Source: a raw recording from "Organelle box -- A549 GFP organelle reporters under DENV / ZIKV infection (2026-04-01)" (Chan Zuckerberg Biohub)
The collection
Live A549 human lung adenocarcinoma cells, each well carrying one GFP-tagged organelle marker (SEC61B, TOMM20, EEA1 or CLTA), were imaged every 6 h on a spinning-disk confocal, in two wells each of uninfected, Dengue-virus and Zika-virus conditions. This allows organelles to be compared across conditions and time. Nobody chose this field for what it shows, so it may be uneventful.
This movie: one field of well A3, to which Dengue virus was added. Left, GFP-SEC61B, a marker for endoplasmic reticulum; right, one plane of label-free phase, reconstructed from brightfield. There are 4 frames, at 0, 6, 12 and 18 h after the first; filming began a few hours after virus was added, with exact delay and dose not given. Scale 0.352 µm per pixel. No channel reports which cells are infected. GFP is a maximum projection that may not span the cells' whole depth, shown reduced in size at gamma 0.7 with fixed contrast; the brightest parts can saturate. Bleaching, drift and focus were not further corrected. Cells can move, divide or detach unseen between frames.

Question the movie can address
Do the distribution and brightness of the endoplasmic reticulum marker, or the cells' appearance in phase, change over 18 h in a Dengue-exposed well, and if so in which cells?

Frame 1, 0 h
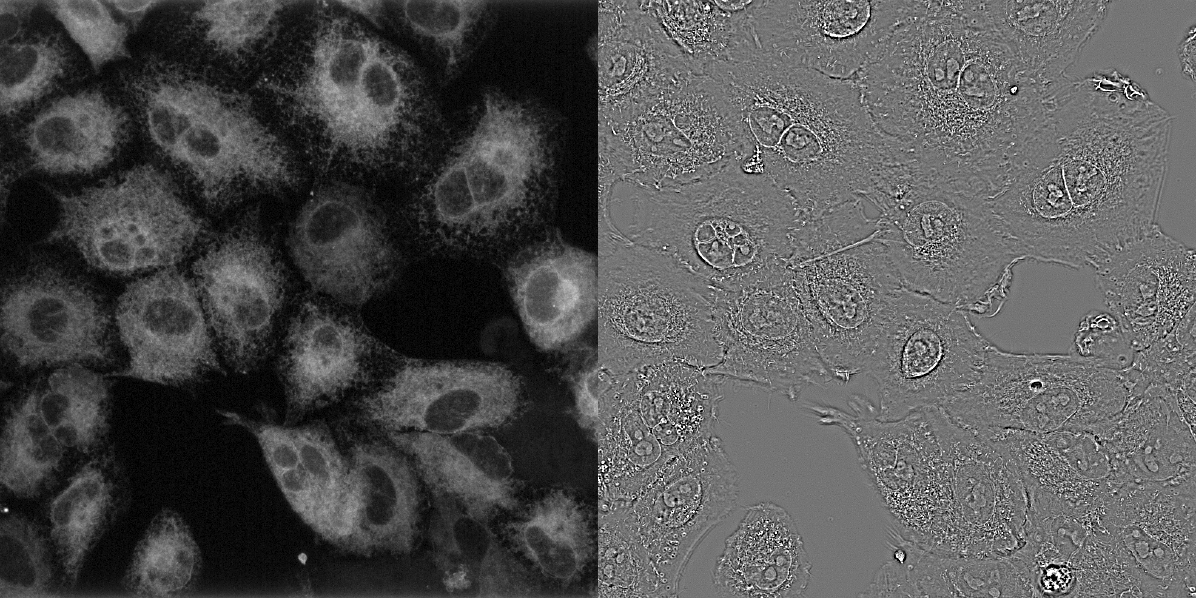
These A549 lung carcinoma cells carry GFP on SEC61B, a subunit of the Sec61 channel that threads new proteins into the endoplasmic reticulum, so the marker traces the ER from the nuclear envelope to the cell edge. Dengue depends on this organelle: in other work, its RNA is translated at the ER, the polyprotein is inserted through the translocon, and viral proteins bend the membrane into replication vesicles, often crowding them beside the nucleus. The movie asks whether such remodelling, or cell damage, becomes visible.

For now, most cells have an ordinary-looking ER: a dense perinuclear mass thins into a lacy peripheral network, SEC61B rims the nuclei, and nuclear interiors stay dark. Most are flat and attached, with granular cytoplasm and distinct nucleoli in phase, and the layer has open gaps. Marker level differs among neighbours, as in the dim cell near the centre, probably reflecting uneven expression or cell thickness. Several cells hold two or more nuclei or nuclear lobes, which probably reflects failed or abnormal division in this cancer line rather than early infection. One cell at the right margin has a bright SEC61B patch against its nucleus, worth following; it could be viral remodelling or simply thick, stacked ER. A few small, compact, highly contrasted bodies are probably dying cells or remnants.

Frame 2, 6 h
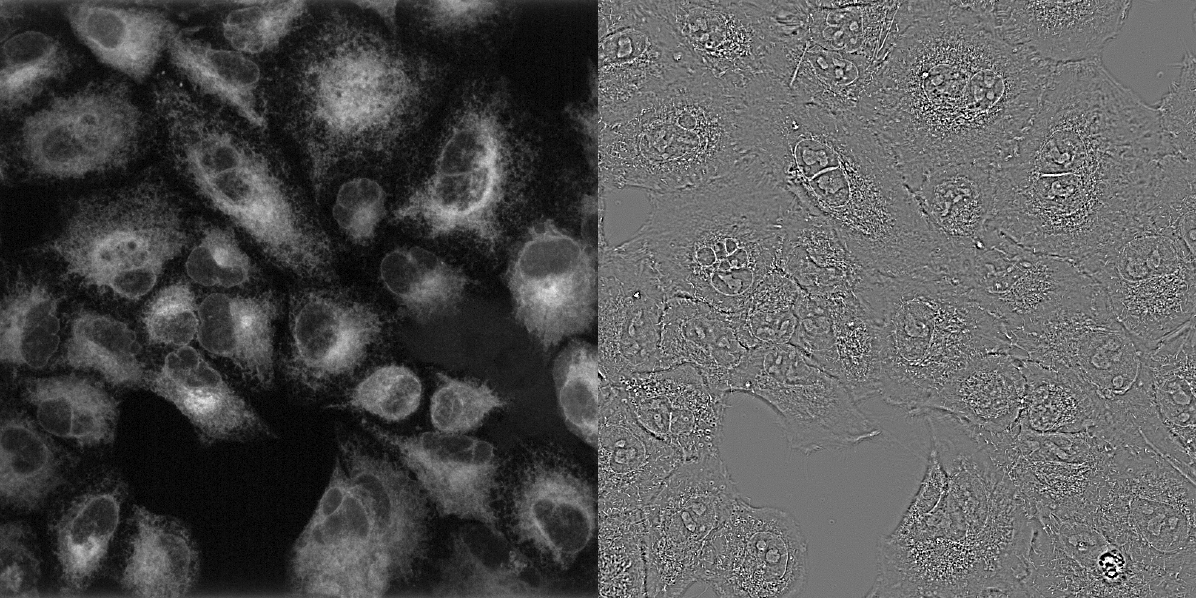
The cells have mainly been proliferating and moving. Where one dim SEC61B cell lay near the centre, two smaller, similarly dim cells now sit close together, and another compact pair lies below them. These are probably daughters that divided between frames, since ER is shared out at mitosis, and more small cells crowd the left-centre. The central gap is now covered by cells, including one with almost no SEC61B signal, while the multinucleate cell beside the lower gap has withdrawn its pointed tip.

ER has also become more lopsided: several cells now hold a bright SEC61B patch against one side of the nucleus, often at an indentation, and the right-margin cell keeps its patch. Dengue replication membranes could build up there, but so could ER stacked in the thick cell centre after division or during migration, and nothing here identifies infection. The multilobed nuclei persist in attached cells with lacy peripheral ER, and phase shows no widespread rounding or detachment, so overt virus-induced damage is not evident.

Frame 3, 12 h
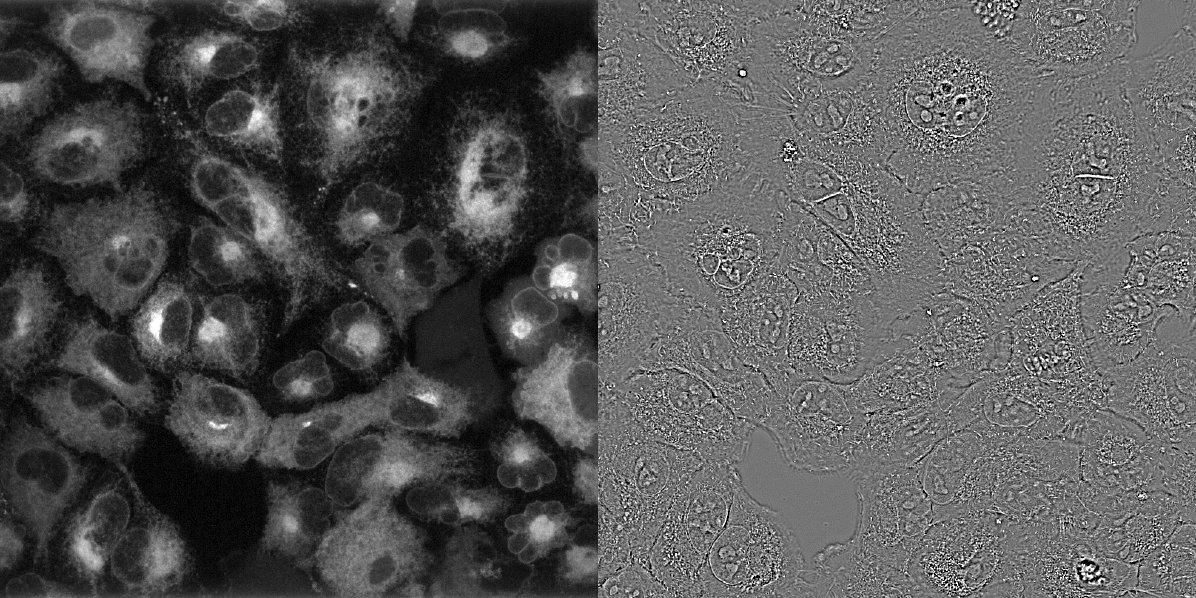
The ER is now being reorganised in many cells. SEC61B gathers into compact, bright masses beside the nucleus, which now hold about 12% of the marker signal, up from about 4% at 6 h, while the most affected cells keep little lacy network. Uninfected fields at the same hour hold only 1-2% in such masses, and a field in a second dengue well shows 14%, so crowding or cell thickness alone is a poor explanation. Nuclei bend or lobe around the masses, some like petals, but uninfected cells also form petal nuclei around loose central ER, so lobing alone does not mark infection.

In other work on brain tumour cells, Zika and a dengue serotype condense ER into ring-shaped compartments, and Zika's dent the nucleus and are caged by microtubules; dengue's matured later, by 48 h (PMC8699624). A related gathering is probably happening here, though ER stress or marker aggregation could contribute.

The response is uneven. Where the right-margin cell lay, two touching cells, probably its daughters, hold very dense masses, one beside a row of bright globules; other cells carry a short SEC61B streak within smoother ER, and the large upper-right cell keeps a peripheral network. Phase shows most cells attached and the lower gap narrowing, so remodelling precedes widespread cell loss. A beaded cluster at the top edge is probably a dying cell.

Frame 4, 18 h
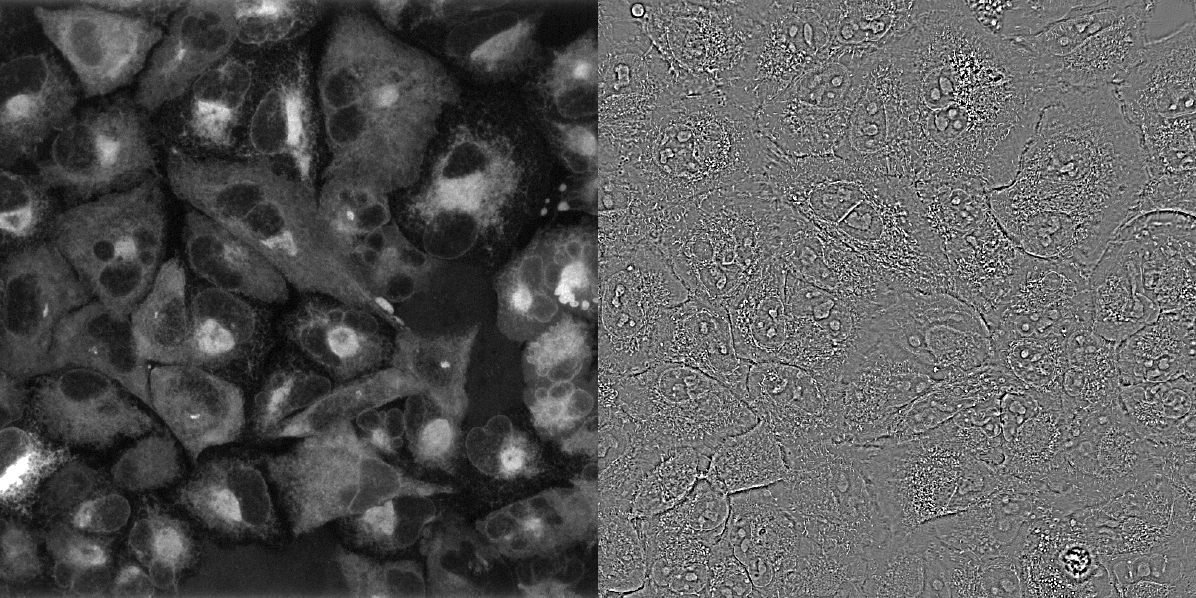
The ER remodelling now takes two clear forms. Dense SEC61B masses beside or between nuclei persist with a thin periphery, but their share of the marker barely grows, from about 12 to 13%. The large upper-right cell, which kept a broad network at 12 h, packs ER between two nuclei that have moved apart, and a cell near the centre holds a ring-like mass that its nuclear lobes surround. The main new change is the other form: SEC61B becomes smooth through the cytoplasm with one small intense spot or patch, as in the elongated central cell and the large upper-centre cell, both lacy before. Fine-textured, lace-poor cytoplasm roughly doubles, from about 14 to 27% of the cytoplasm measured. Lacy neighbours argue against a field-wide focus loss, and nuclei nearly as dark as marker-negative cells argue against GFP simply being released.

These could be stages or different responses to dengue. Uninfected fields at this hour hold under 3% of the marker in compact masses, and a second dengue well resembles this one, so the masses go with virus exposure; smooth ER also occurs in some uninfected cells and is less specific. Viral membrane gathering is probable, but stress or marker aggregation remains possible. Phase shows the lower gap covered and most cells attached, with only isolated compact, probably dying bodies. Through 18 h, ER reorganisation outpaces visible cell death, though no label shows which cells are infected.

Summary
SEC61B is part of the ER's protein-conducting channel, so it shows where the membranes lie that dengue, in other work, uses for protein production and replication. At 0 h most A549 cells had dense perinuclear ER grading into peripheral lace. By 6 h, probable daughter cells and cell movement had altered the layer, and several cells had one-sided ER patches beside their nuclei. At 12 h, compact masses were common and peripheral lace was often reduced; the masses' share of the marker rose from under 1% at 0 h to about 4% at 6 h and 12% at 12 h, then levelled off at about 13%. By 18 h a second pattern had spread: smooth cytoplasmic signal with a small intense spot or patch. Most cells stayed attached and covered the lower gap. Uninfected fields held under 3% of the marker in such masses at every time, while a field in a second dengue well reached about 15%. Viral gathering of ER membrane around replication sites is therefore a probable explanation, but ER stress and marker aggregation remain possible; crowding alone is unlikely, since uninfected layers also filled in.

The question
Largely answered for the well, not for single cells. The ER marker clearly changes distribution: early patches appear at 6 h, compact masses at 12 h, and both patterns are widespread at 18 h. Brightness rises within masses and spots, while typical marker brightness across cell area stays flat, which fits redistribution; field brightness rises mainly as cells fill the gaps, and projection and saturation prevent a measure of total SEC61B. Changed cells are scattered through the field and include large cells with several nuclei or lobes as well as smaller cells; some keep lace. Phase shows division-related crowding and gap closure, both also seen without virus, with no widespread rounding or detachment. Compact masses distinguish the dengue fields from three uninfected fields, but lobed nuclei do not. A Zika field gained masses more modestly, to about 6%. Which cells are infected cannot be answered without an infection label, and few wells were compared.

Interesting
1. Petal-like nuclei surround ER masses, clearly at 12 and 18 h, but uninfected cells also form petal nuclei around looser central ER. Lobing may therefore come from ordinary forces around the cell centre, with dense viral membrane occupying the hollow. The cytoskeleton's role is unsettled: microtubules shape Zika's compartment in one study (PMC8699624), yet its clusters move to the nucleus without them in another (PMC10754076). Confidence is high for the association, low for virus-driven deformation. Test by scoring lobes in infected and uninfected cells, with and without microtubule or vimentin disruption.

2. Some lacy cells become smooth with one intense spot, including the large upper-centre cell between 12 and 18 h. Finely fragmented ER, altered marker retention or a later infection stage could explain this; smooth ER is also present in some uninfected cells. Confidence is high for the pattern, low for the cause. Test with an ER luminal marker, dsRNA and NS3 staining, and correlative electron microscopy.

3. That same cell's phase granules are already coarse around its nuclei at 12 h, when a few larger bodies match holes in its ER; by 18 h the granules lie to one side, near its SEC61B spot. They could be lipid droplets, lysosomes or displaced organelles, and some uninfected cells also carry coarse granules. Confidence is moderate for the clustering, low for identity. Test with lipid-droplet and lysosome dyes in infected and uninfected wells.

